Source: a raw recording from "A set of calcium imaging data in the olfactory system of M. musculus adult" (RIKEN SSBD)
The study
In vivo two-photon GCaMP imaging of sensory neuron cell bodies, their axon terminals in olfactory bulb glomeruli, and mitral/tufted cells, comparing activity during nasal airflow (natural breathing, artificial sniffing or continuous flow) and during odors at several dilutions.

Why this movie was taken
It is one odor recording of that collection, in a living, tracheotomized adult mouse under artificial sniffing (one cycle per 0.6 s, inferred). Mitral/tufted cells of the olfactory bulb, inferred to be dendrites in glomeruli, carry GCaMP3 (brighter when calcium rises). Odor: ethyl hexanoate 1:100 (from the file name). Stimulus times are not recorded; onset near 55 s is inferred from signals in sampled trials of the series, and offset is unknown. Both panels show the same 509 x 509 µm field. Left: fluorescence, gray. Right: dF/F against the 48-53 s mean; black no change, red to yellow to white increases, blue to cyan decreases. 88 frames, 0.429 s apart, 3-frame running mean, 39.9-77.3 s of an 81 s recording. No motion or bleaching correction; detector offset not subtracted. Single sniffs are not resolved; fast flicker or banding may be aliasing.

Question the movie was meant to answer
Does fluorescence in this field change around the inferred odor time, and if so where, in which direction and for how long?

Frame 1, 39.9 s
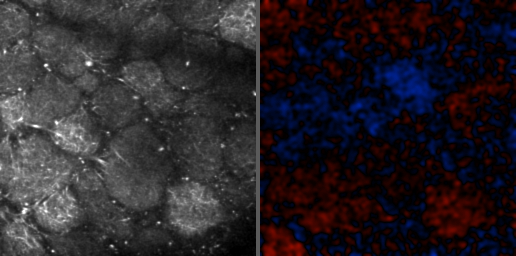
Mitral and tufted cells, the output neurons of the olfactory bulb, fill this field with what are probably their apical dendritic tufts. Each rounded, finely fibrous territory, roughly 45 to 150 µm across, is a glomerulus. In the mouse bulb, a glomerulus gathers axons from sensory neurons that share one odorant receptor, and these axons release glutamate onto the tufts. Depolarized tufts admit calcium, which brightens GCaMP3, while periglomerular and short-axon cells inhibit both terminals and tufts, so an odor can either raise or lower the signal. The brighter, strand-rich glomeruli probably hold more indicator or more labeled dendrites, since resting brightness does not by itself measure activity. The bright strands running between glomeruli are probably dendritic shafts or other labeled processes.

The experiment will test which glomeruli respond to ethyl hexanoate, an ester, on top of the drive from artificial sniffing, since airflow alone can excite sensory neurons.

About 15 s before the inferred odor onset, the network is at rest but not silent. One glomerulus above the center sits about 10% below its 48–53 s reference, while a strand-rich one at the lower edge sits slightly above. These weak, glomerulus-sized offsets suggest fluctuating spontaneous or sniff-driven activity, although the broader bands could come from sniff aliasing or slow drift.

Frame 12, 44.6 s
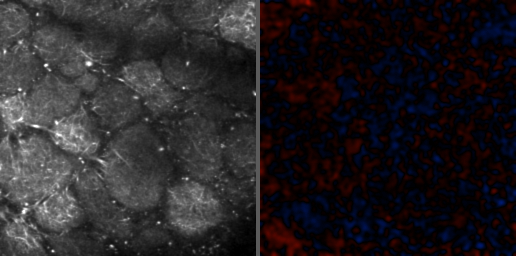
The mitral/tufted network stays at its resting level, and no glomerulus shows a lasting change. The dip in the glomerulus above the center and the rise in the strand-rich one at the lower edge are both gone within about a second. They were therefore brief fluctuations, weaker evidence for activity specific to a glomerulus than I first suggested.

A group of neighboring glomeruli on the left side then brightens faintly around 40.8 s, fades, partly returns around 42.5–43.8 s and is almost level again by 44.6 s. Because these glomeruli probably receive different receptor types, their shared rise points to a common influence rather than one odor channel. That could be airflow-driven input or bulb-wide changes in excitability, but sampling each 0.6 s sniff every 0.429 s could create a false beat of about 1.5 s, and slight tissue motion could add to it. An odor response will have to be stronger, longer and confined to particular glomeruli to stand out from this background.

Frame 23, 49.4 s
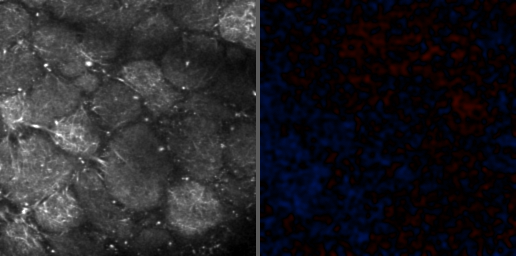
Mitral and tufted cells remain in their pre-odor state, with weak, recurring calcium-signal fluctuations and no sustained response. The group of glomeruli on the left, including the large one at the left edge, brightens at about 45.5 s, falls back, brightens again near 46.8 and 48.5 s, then dips slightly below reference by 49.4 s. At that last moment some glomeruli in the upper middle and right are slightly above reference, so the whole field does not rise and fall together.

The spacing of roughly 1.3–1.7 s strengthens the earlier suspicion of a 1.5 s beat between sniffing and sampling. If so, the dendrites may be following each sniff through airflow-driven input, with the left group more strongly coupled, and the slow rhythm is only apparent. Breathing-related tissue motion could give the same pattern. Dendritic structure and resting brightness otherwise look unchanged, so this sets the fluctuation level an odor response must exceed.

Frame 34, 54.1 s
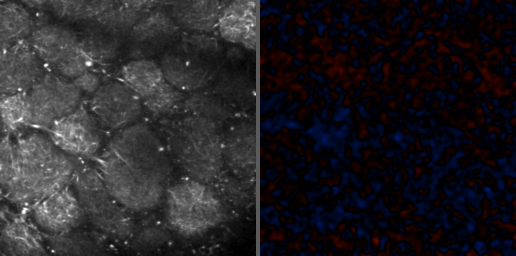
Mitral and tufted cells stay at rest up to the last moment before the inferred odor onset, with weak calcium fluctuations but no glomerulus committed to a lasting change. The left group keeps rising faintly, near 50.2, 51.5 and 52.8 s, so its peaks have recurred about every 1.5 s since 40.8 s. That is the beat expected when a 0.6 s sniff is sampled every 0.429 s, so these dendrites are probably following each sniff through airflow-driven input.

The rhythm belongs to particular glomeruli. The left group, the elongated one above the center, and the strand-rich ones at lower right and in the upper right corner show it at about 2–4%, while the large central glomerulus shows almost none. Tissue motion across the whole field fits that contrast poorly. The three-frame averaging shrinks this beat about fivefold, so the true swing per sniff is probably larger. At 50.2 s a dim glomerulus between the strand-rich one at lower left and the large central one also brightens, but it is level within about a second.

Much of this interval defines the reference, so near-zero averages are partly built in, but 54.1 s lies outside it and also shows no sustained odor-like response.

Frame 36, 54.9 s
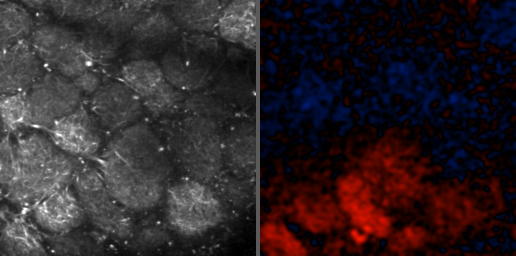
Mitral and tufted cells now respond, probably to ethyl hexanoate: between 54.5 and 54.9 s, calcium rises across several glomeruli in the lower half of the field, well above the earlier fluctuations. The dim glomerulus between the strand-rich pair at lower left and lower right rises most, followed by the one in the lower left corner, the large central one and the lower-left strand-rich one. The lower-right one rises less. Odor-activated sensory axons are probably releasing glutamate onto the tufts, which depolarize and admit calcium. The strongest rise is in a dim glomerulus, showing that resting brightness did not predict responsiveness.

Several receptor channels may be recruited at this high concentration, though out-of-focus light could blur their borders. The upper glomeruli stay near or slightly below reference, too weakly to claim inhibition. If each image is scanned from top to bottom, an onset partway through a scan would also spare the top, so their silence is not yet evidence of odor selectivity.

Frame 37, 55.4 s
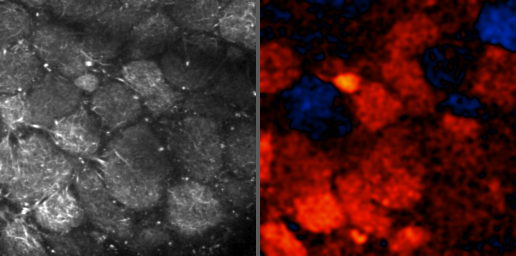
Odor-evoked excitation now reaches glomeruli across the field, including the upper half that was silent at 54.9 s. This fits an onset caught partway through a scan, so the earlier lower-half bias was probably about timing rather than odor selectivity. The strongest rise is now in a small glomerulus above the large dim one left of center, followed by the lower-left strand-rich glomerulus and the one in the lower left corner. My ranking of the dim lower glomerulus as strongest was therefore premature, while the lower-right strand-rich one stays only weakly raised, near 7%.

Sharp glomerular borders indicate separate receptor channels, each driving its own tufts to a different degree. The large dim glomerulus sits about 5% below reference beside strongly excited neighbors, but it was just as low at 54.9 s, before the upper field responded, so this is not yet evidence of odor-evoked inhibition. The strand-rich one in the upper right corner dips further, to about 12% below. Periglomerular or short-axon cells recruited by active glomeruli may be inhibiting it, but reduced spontaneous or airflow-driven input is also possible, and the decrease is small and brief so far.

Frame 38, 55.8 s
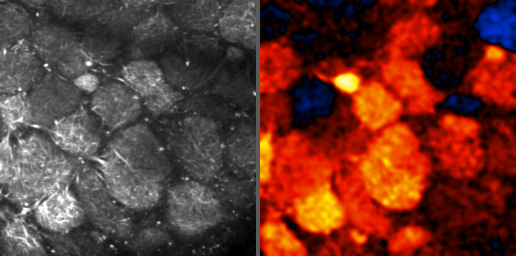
Odor-evoked excitation is still building in mitral and tufted dendrites, with the strongest gains in glomeruli that had already begun to rise. The small glomerulus above the large dim one leads clearly, and the thin process joined to it rises too, probably a dendrite carrying the depolarization beyond the tuft. The large central glomerulus has climbed steeply across its whole area, alongside its upper-left neighbor and the lower-left strand-rich one. Repeated sniffs probably add input faster than GCaMP3 signals decay, although slow indicator kinetics and the three-frame averaging also stretch a sudden onset into a ramp.

The lower-right strand-rich glomerulus is raised only about 10%, so recruitment is broad but strongly graded. The upper-right corner glomerulus falls to about 16% below reference, a second low time point, which makes suppression there more plausible. The large dim glomerulus is now below reference only in its upper-left part, by about as much as before the upper field responded; its lower and right parts have risen slightly, so inhibition there looks doubtful, though light from excited neighbors could mask it.

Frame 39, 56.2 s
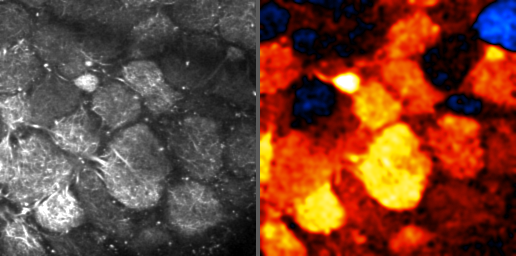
Excitation is now diverging between glomeruli instead of rising everywhere. The large central glomerulus makes the biggest gain, almost throughout its tuft, and the shafts entering its left side brighten with it, probably dendrites carrying depolarization or calcium out of the tuft. Its middle-right sector rises with the rest but only about 60% as much, perhaps because less responsive dendrites or part of another glomerulus lie there; this sector is also dim at rest, so background light may dilute its relative rise. The small leading glomerulus and the lower-left strand-rich one rise further, while the central one's upper-left neighbor gains less.

The dim lower glomerulus, among the earliest to respond, is already fading. An early peak there and a slow build in the central glomerulus suggest channel-specific timing, possibly through receptor adaptation or local inhibition, though one short decline could be sniff-sampling fluctuation.

The upper-right corner glomerulus falls to about 27% below reference, a third consecutive low point that strengthens the case for odor-evoked suppression. The large dim glomerulus stays within a few percent of reference.

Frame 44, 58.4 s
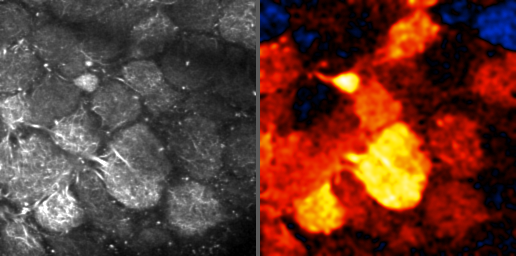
The response has split into sustained and transient channels. The large central glomerulus peaks near 56.7 s at almost double its resting signal and then holds a high plateau with the shafts at its left side, while the lower-left strand-rich glomerulus and the one at top center also persist. GCaMP3 signals usually decay within about a second of a brief input, so these tufts are probably still driven at each sniff. The central glomerulus's middle-right sector keeps to about 60% of the lower part's rise throughout, so it follows the same time course more weakly.

The elongated glomerulus right of the small leading one sinks from about 45% to 10% above reference, and those at the right edge and lower left corner fade too. A compact structure at the right-edge glomerulus, about 25–30 µm across and so probably a small tuft rather than a single cell body, loses half its rise between 56.7 and 57.1 s and is near rest by 58.0 s. Receptor adaptation, presynaptic inhibition or weaker input could explain these losses.

The upper-right corner glomerulus stays suppressed throughout, though less deeply by the end. Such persistence favors a real odor-linked decrease, probably lateral inhibition or lost tonic drive, over fluctuation. In other work, odor-inhibited glomerular signals probably arose postsynaptically [PMC3578271].

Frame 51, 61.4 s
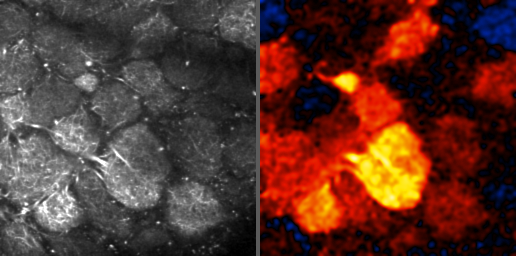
Mitral and tufted cells are still driven, but excitation is slowly running down, with no abrupt drop that would mark odor offset. The lower-left strand-rich glomerulus and the top-center one weaken steadily, while the small leading glomerulus and its process dim but stay strongly raised. The large central glomerulus loses proportionally less, and the shafts at its left side hold their calcium. Receptor adaptation, presynaptic inhibition of sensory axons or falling odor delivery could each explain the decline. Bleaching may contribute, but the unequal losses suggest it is not the only cause.

The central glomerulus's middle-right sector remains proportionally weaker, declining in step with the rest of the tuft, so its dendrites appear to share the same drive at lower strength.

Suppression in the upper-right corner glomerulus persists, and the upper-left corner also remains below reference. The large dim glomerulus stays within about 2% of reference, no more than its resting fluctuation, so it shows no clear suppression here.

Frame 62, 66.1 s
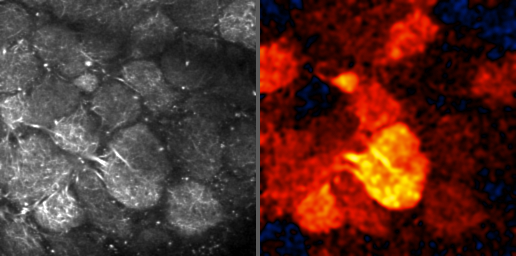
Mitral and tufted cells are still driven more than 11 s after the response began, but excitation keeps waning gradually, with no step that would mark odor offset. The small leading glomerulus loses about a third of its remaining rise, and the lower-left strand-rich one declines after a brief upturn near 62.3 s. The large central glomerulus now weakens too, by a similar proportion in its upper and lower parts, while the shafts on its left stay about 90–100% above rest. Trunk and tuft calcium therefore diverge, perhaps because dendritic shafts clear calcium more slowly or keep carrying spikes. The central tuft also ripples with the 1.5 s sniff-sampling beat it lacked before odor, so its drive probably arrives with each sniff.

The rounded glomerulus at the upper-left edge does not decline, so falling odor delivery or bleaching alone cannot explain the pattern; channel-specific adaptation or inhibition probably contributes. The lower-left corner glomerulus, excited early, is back around reference. A territory just left of the top-center glomerulus, silent earlier in the odor, slowly rises to about 10%. Suppression in the upper-right corner continues, fluctuating between about 4 and 12% below rest.

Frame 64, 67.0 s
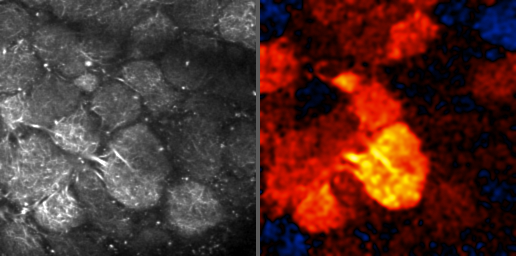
Mitral and tufted cells remain driven about 12 s after the response began, and the main pattern of excitation barely changes. The large central glomerulus and its left-hand shafts keep most of their calcium, so input to these dendrites probably continues with each sniff.

Weaker channels shift more. The dim lower glomerulus, one of the first to respond, sinks stepwise to about 9% above reference, while the lower-right strand-rich and right-edge glomeruli also dim slightly. The large left glomerulus holds its modest rise. These unequal changes fit residual drive fading in some channels, but they are close to the earlier sniff-related fluctuations, so they do not mark odor offset.

The upper-right corner glomerulus dips to about 10% below reference again by 67.0 s. Its inhibition, or loss of tonic drive, probably persists and fluctuates.

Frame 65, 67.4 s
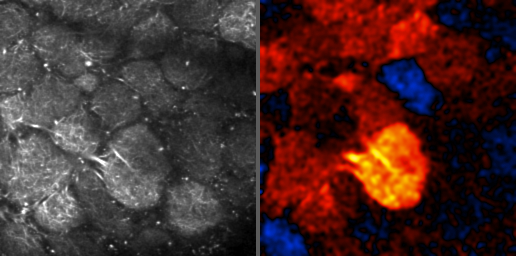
Mitral and tufted cells probably lose odor drive here. Within one frame step, several excited glomeruli fall together while the suppressed one recovers, the first change abrupt and widespread enough to suggest odor offset. The small leading glomerulus, the central one's upper-left neighbor and the lower-left strand-rich one lose much of their rise. The elongated glomerulus right of the leading one, already near reference, drops well below it across its whole tuft, and the lower-left corner glomerulus falls below it too. Loss of tonic input or offset-triggered inhibition could cause these undershoots.

Meanwhile, the upper-right corner glomerulus returns close to reference, which suggests release from odor-linked inhibition. The large dim glomerulus and a dim one near that corner rise about 10% above rest, but neither was clearly suppressed during odor, so their brightening may be an offset response rather than release. Opposite changes argue against bleaching or a field-wide drift, though a sniff-phase fluctuation remains possible until the pattern persists.

The large central glomerulus and its shafts decline only modestly, perhaps through lingering input or slow calcium clearance.

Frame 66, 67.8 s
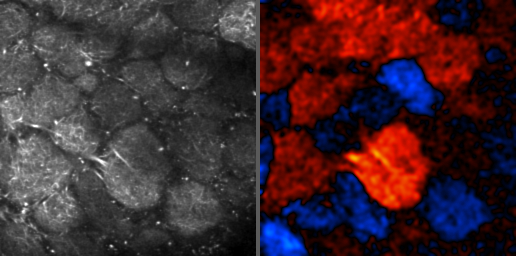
Odor offset is now more convincing: excitation keeps collapsing across mitral and tufted tufts, and several channels fall below rest. The large central glomerulus, which had declined only modestly, loses a large share of its calcium throughout its tuft. Its left-hand shafts dim too but remain its strongest signal, so lingering input or slow clearance is possible. The three-frame average stretches any abrupt loss, making the true decay speed uncertain.

The central one's upper-left neighbor, the lower-left strand-rich glomerulus and the dim lower one cross from raised or near-reference levels to slightly below it, joined by the lower-right strand-rich one. The elongated and lower-left corner glomeruli sink deeper. Undershoot in so many channels could reflect offset inhibition, adapted sensory neurons responding less to airflow, or part of a sniff beat.

The large dim glomerulus instead rises to about 15% above reference, as do dim ones in the upper right. That argues against field-wide drift. Because these tufts were not clearly below rest during odor, an offset excitation fits at least as well as release from inhibition; in other work, some juxtaglomerular cells respond to odor offset [PMC3578271]. Its persistence is untested.

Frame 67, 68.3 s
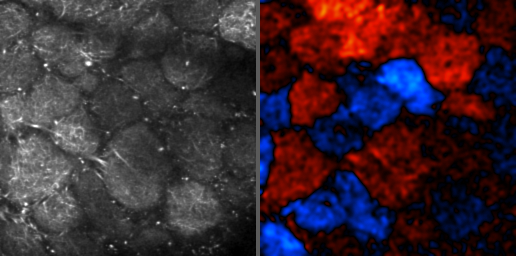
Mitral and tufted cells of the large central glomerulus now lose most of their remaining calcium together, so their odor drive has probably ended and any lingering input was brief. The tuft stays only about 10% above rest; its left-hand shafts fall as well but remain strongest, consistent with slower clearance there.

Undershoot deepens in the elongated glomerulus, the central one's upper-left neighbors, and the dim lower and lower-left strand-rich glomeruli. Adapted sensory neurons responding less to airflow, or persisting local inhibition, could hold them below baseline. The lower-right strand-rich glomerulus is instead nearly back to reference, so its dip was too brief to count as a firm offset undershoot.

The large dim glomerulus stays above rest. At the top of the field two neighbors part ways: the top-center glomerulus, excited during odor, is losing its rise, while the territory just to its left climbs to almost 30%. A dim one in the upper right rises too. These gains fit disinhibition or an offset response in channels the odor had barely excited. Because the top and bottom are scanned at different sniff phases, aliasing could also contribute to this contrast.

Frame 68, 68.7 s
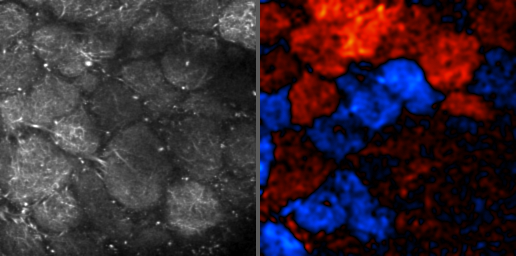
Mitral and tufted cells of the large central glomerulus have essentially finished their odor response: the tuft's calcium is back around rest, with its left part marginally below. Its left-hand shafts no longer stand out either, so any slower clearance there lasted only about one frame step, too short to separate from the three-frame averaging. The large left glomerulus is back near 6%, after losing most of its modest rise since 67.0 s, suggesting that it too had still been receiving odor drive.

Undershoot now follows different courses. The central glomerulus's upper-left neighbors sink slightly further, whereas the elongated glomerulus, the deepest, begins to recover. Adapted sensory input or persisting local inhibition could produce both, relaxing at different rates. The lower-right strand-rich glomerulus reaches reference, confirming that its dip was brief.

The large dim glomerulus and a dim one in the upper right stay raised, and the territory left of the top-center glomerulus climbs further, past 30%. This adds some support for disinhibition or an offset response, although averaged neighboring frames share data and sniff aliasing remains possible.

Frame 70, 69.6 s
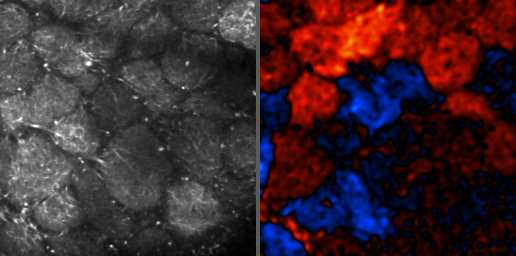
Mitral and tufted cells are now leaving their post-odor undershoot, at different rates. The elongated glomerulus recovers fastest, losing much of its deficit by 69.1 s and staying shallower at 69.6 s. The strand-rich neighbor just up and left of the large central glomerulus follows, nearly reaching reference. Its dimmer neighbor above stays low, most clearly along the lower rim and left part of the tuft, and the dim lower glomerulus does not recover. Locally persisting inhibition or sensory axons at different stages of recovery from adaptation could explain this spread; a common drift or a single sniff-phase change fits less well.

The large dim glomerulus, left of this low group, rises again to about 20%. The territory left of the top-center glomerulus climbs further, to more than 35%, and the dim upper-right glomerulus stays raised. The upper-right corner glomerulus, suppressed during odor, is now about 13% above rest, supporting release from inhibition or restored tonic drive. Raised calcium about 2 s after the inferred offset is harder to attribute to one brief sniff fluctuation, though slower aliasing remains possible.

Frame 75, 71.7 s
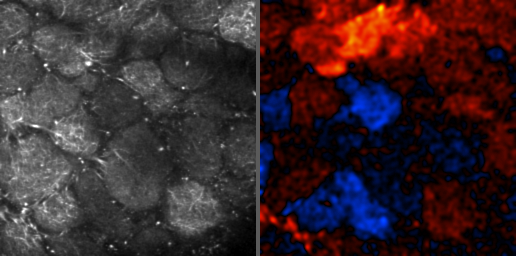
Most mitral and tufted tufts are now settling back toward rest, while a few hold an offset more than 4 s after the inferred odor offset. The elongated glomerulus completes its recovery by about 70.4 s, and the lower-left corner one loses most of its deficit by 71.7 s. Excess calcium fades too: the dim upper-right glomerulus drops first between 69.6 and 70.0 s, and the large dim one eases unevenly from about 20% to 8%. Their post-odor rise was therefore transient, perhaps brief disinhibition or an offset response.

The territory left of the top-center glomerulus does the opposite, building to its peak of about 40% above rest some 3–4 s after offset. Such a slow climb suggests lasting excitability or delayed disinhibition rather than a brief offset burst.

The dim neighbor above the strand-rich one stays low, now more evenly across its tuft. The lower-left strand-rich glomerulus and its dim neighbor stay low as well. Sniff aliasing explains such steady offsets poorly, and random focal drift is unlikely because the same glomeruli show similar offsets in two repeat trials of this odor. Lasting sensory adaptation or inhibition could hold tufts low. The low dim neighbor has also lost most of its sniff beat, which favors reduced airflow-driven input there. The lower-right strand-rich glomerulus merely fluctuates near rest.

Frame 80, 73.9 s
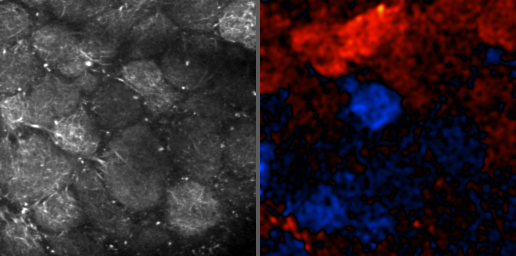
Mitral and tufted tufts continue to relax toward rest at unequal rates, about 6 s after the inferred odor offset. The dim lower glomerulus recovers most, losing much of its deficit in steps from 72.6 s, so its low state was slow but reversible. Its lower-left strand-rich neighbor stays about 10% low, and the dim tuft above the strand-rich glomerulus near the center barely changes. Lasting local inhibition or sensory axons recovering slowly from adaptation could hold those tufts low.

The raised group at the top of the field also runs down. The top-center glomerulus on its right side loses more than half of its excess, while the territory to its left falls from about 40% to 25% and stays clearly raised. Because this signal spans neighboring tufts, it may reflect shared excitability rather than one receptor channel. The large dim glomerulus is back near rest. The upper-right corner glomerulus is still slightly raised at 73.9 s, so its odor-period suppression has not returned. The lower-right strand-rich one only fluctuates.

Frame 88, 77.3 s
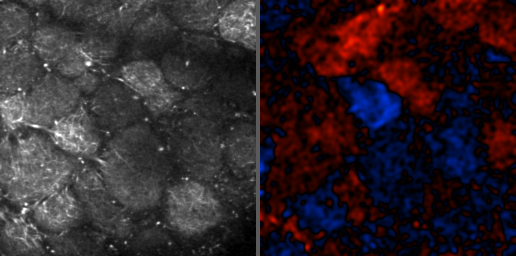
Mitral and tufted tufts end the recording mostly near rest, about 10 s after the inferred odor offset, and none regains its odor-period excitation. The dim lower glomerulus completes its recovery by 74.3 s and briefly overshoots to about 9% before settling. The lower-left strand-rich tuft stays slightly low and the dim one above the strand-rich glomerulus near the center stays about 12% low, so lasting sensory adaptation or local inhibition remains possible. The territory left of the top-center glomerulus runs down further but still ends about 20% above rest, while the top-center glomerulus itself nearly reaches rest.

The elongated glomerulus, once the deepest undershoot, rises modestly above rest by 76.9 s and holds at 77.3 s, while its low neighbor barely changes. Two repeat trials of this odor show no such clear late rise, so spontaneous or sniff-related input is more likely than a reproducible rebound. The lower-right strand-rich glomerulus peaks briefly near 76.0 s, a fluctuation.

Overall, the field shows about 12 s of glomerulus-specific excitation with one clear decrease, in the upper-right corner, and weaker ones, then mixed aftereffects that outlast the recording.

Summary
Olfactory sensory axons sharing one receptor type converge on a glomerulus and excite mitral/tufted dendrites, whose calcium brightens GCaMP3; local interneurons can oppose this drive. From 39.9 to 54.1 s the network showed only weak fluctuations. In some glomeruli they repeated every 1.5 s, the beat expected from sampling a 0.6 s sniff, and the large central glomerulus lacked them, so they probably report airflow-driven input.

Excitation appeared at 54.9 s in the lower field and everywhere by 55.4 s, an onset caught partway through a scan. Channels then diverged: several faded within about 3 s, while the large central glomerulus peaked near 56.7 s at almost double its resting signal and waned slowly; its left-hand shafts barely declined. The upper-right corner glomerulus fell up to 27% below rest.

At 67.4 s excitation began collapsing and the central glomerulus was near rest by 68.7 s. Several tufts undershot, the elongated one deepest. The large dim glomerulus rose, as did a territory left of the top-center glomerulus, which reached about 40% near 71 s. Most aftereffects relaxed over 2–7 s, but a few lasted to 77.3 s. Adaptation and local inhibition are probable causes, but neither was measured directly.

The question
Yes. Fluorescence changes close to the inferred onset, first at 54.9 s and across the field by 55.4 s. Most responding glomeruli increase, led first by the small one above the large dim glomerulus; the large central one and its shafts are the main sustained responders. The upper-right corner decreases clearly, the upper-left corner weakly. The strongest rises last about 12 s, until a coordinated fall at 67.4–68.7 s; others last only seconds. Mixed offsets follow, some to 77.3 s.

Two repeat trials of the same field show the same timing, responders, suppressed corner and most aftereffects, which makes chance or random focal drift unlikely. Odor causation is still inferred, because stimulus times and a blank trial are missing, and the end of the slowest aftereffects lies beyond the recording.

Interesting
1. The elongated glomerulus, strongly excited by 56.2 s, is near reference by 59 s, then up to 28% below rest at 67.4–68.7 s, recovering by 70.4 s. The undershoot recurs in both repeats and is fairly certain; its cause is not. Its sensory axons may adapt, or inhibition may outlast the odor. Imaging axon terminals in the same glomerulus, with and without GABA-B blockade or airflow, could separate these.

2. The large dim glomerulus and the territory left of top center are barely changed for most of the odor period, yet rise after offset in all three trials. This looks more like an offset response or disinhibition than simple recovery from suppression; OFF responses are known in juxtaglomerular cells [PMC3578271]. Confidence in the rise is high, in the mechanism low. Varied odor durations would test whether it follows offset.

3. The central glomerulus shows no sniff beat before or after odor but a clear one during it, so ethyl hexanoate probably drives it anew with each sniff. Meanwhile its tuft declines uniformly while its shafts hold. Confidence is moderate, since sniffs are not resolved. Faster, sniff-triggered imaging of tuft and shaft would test both.

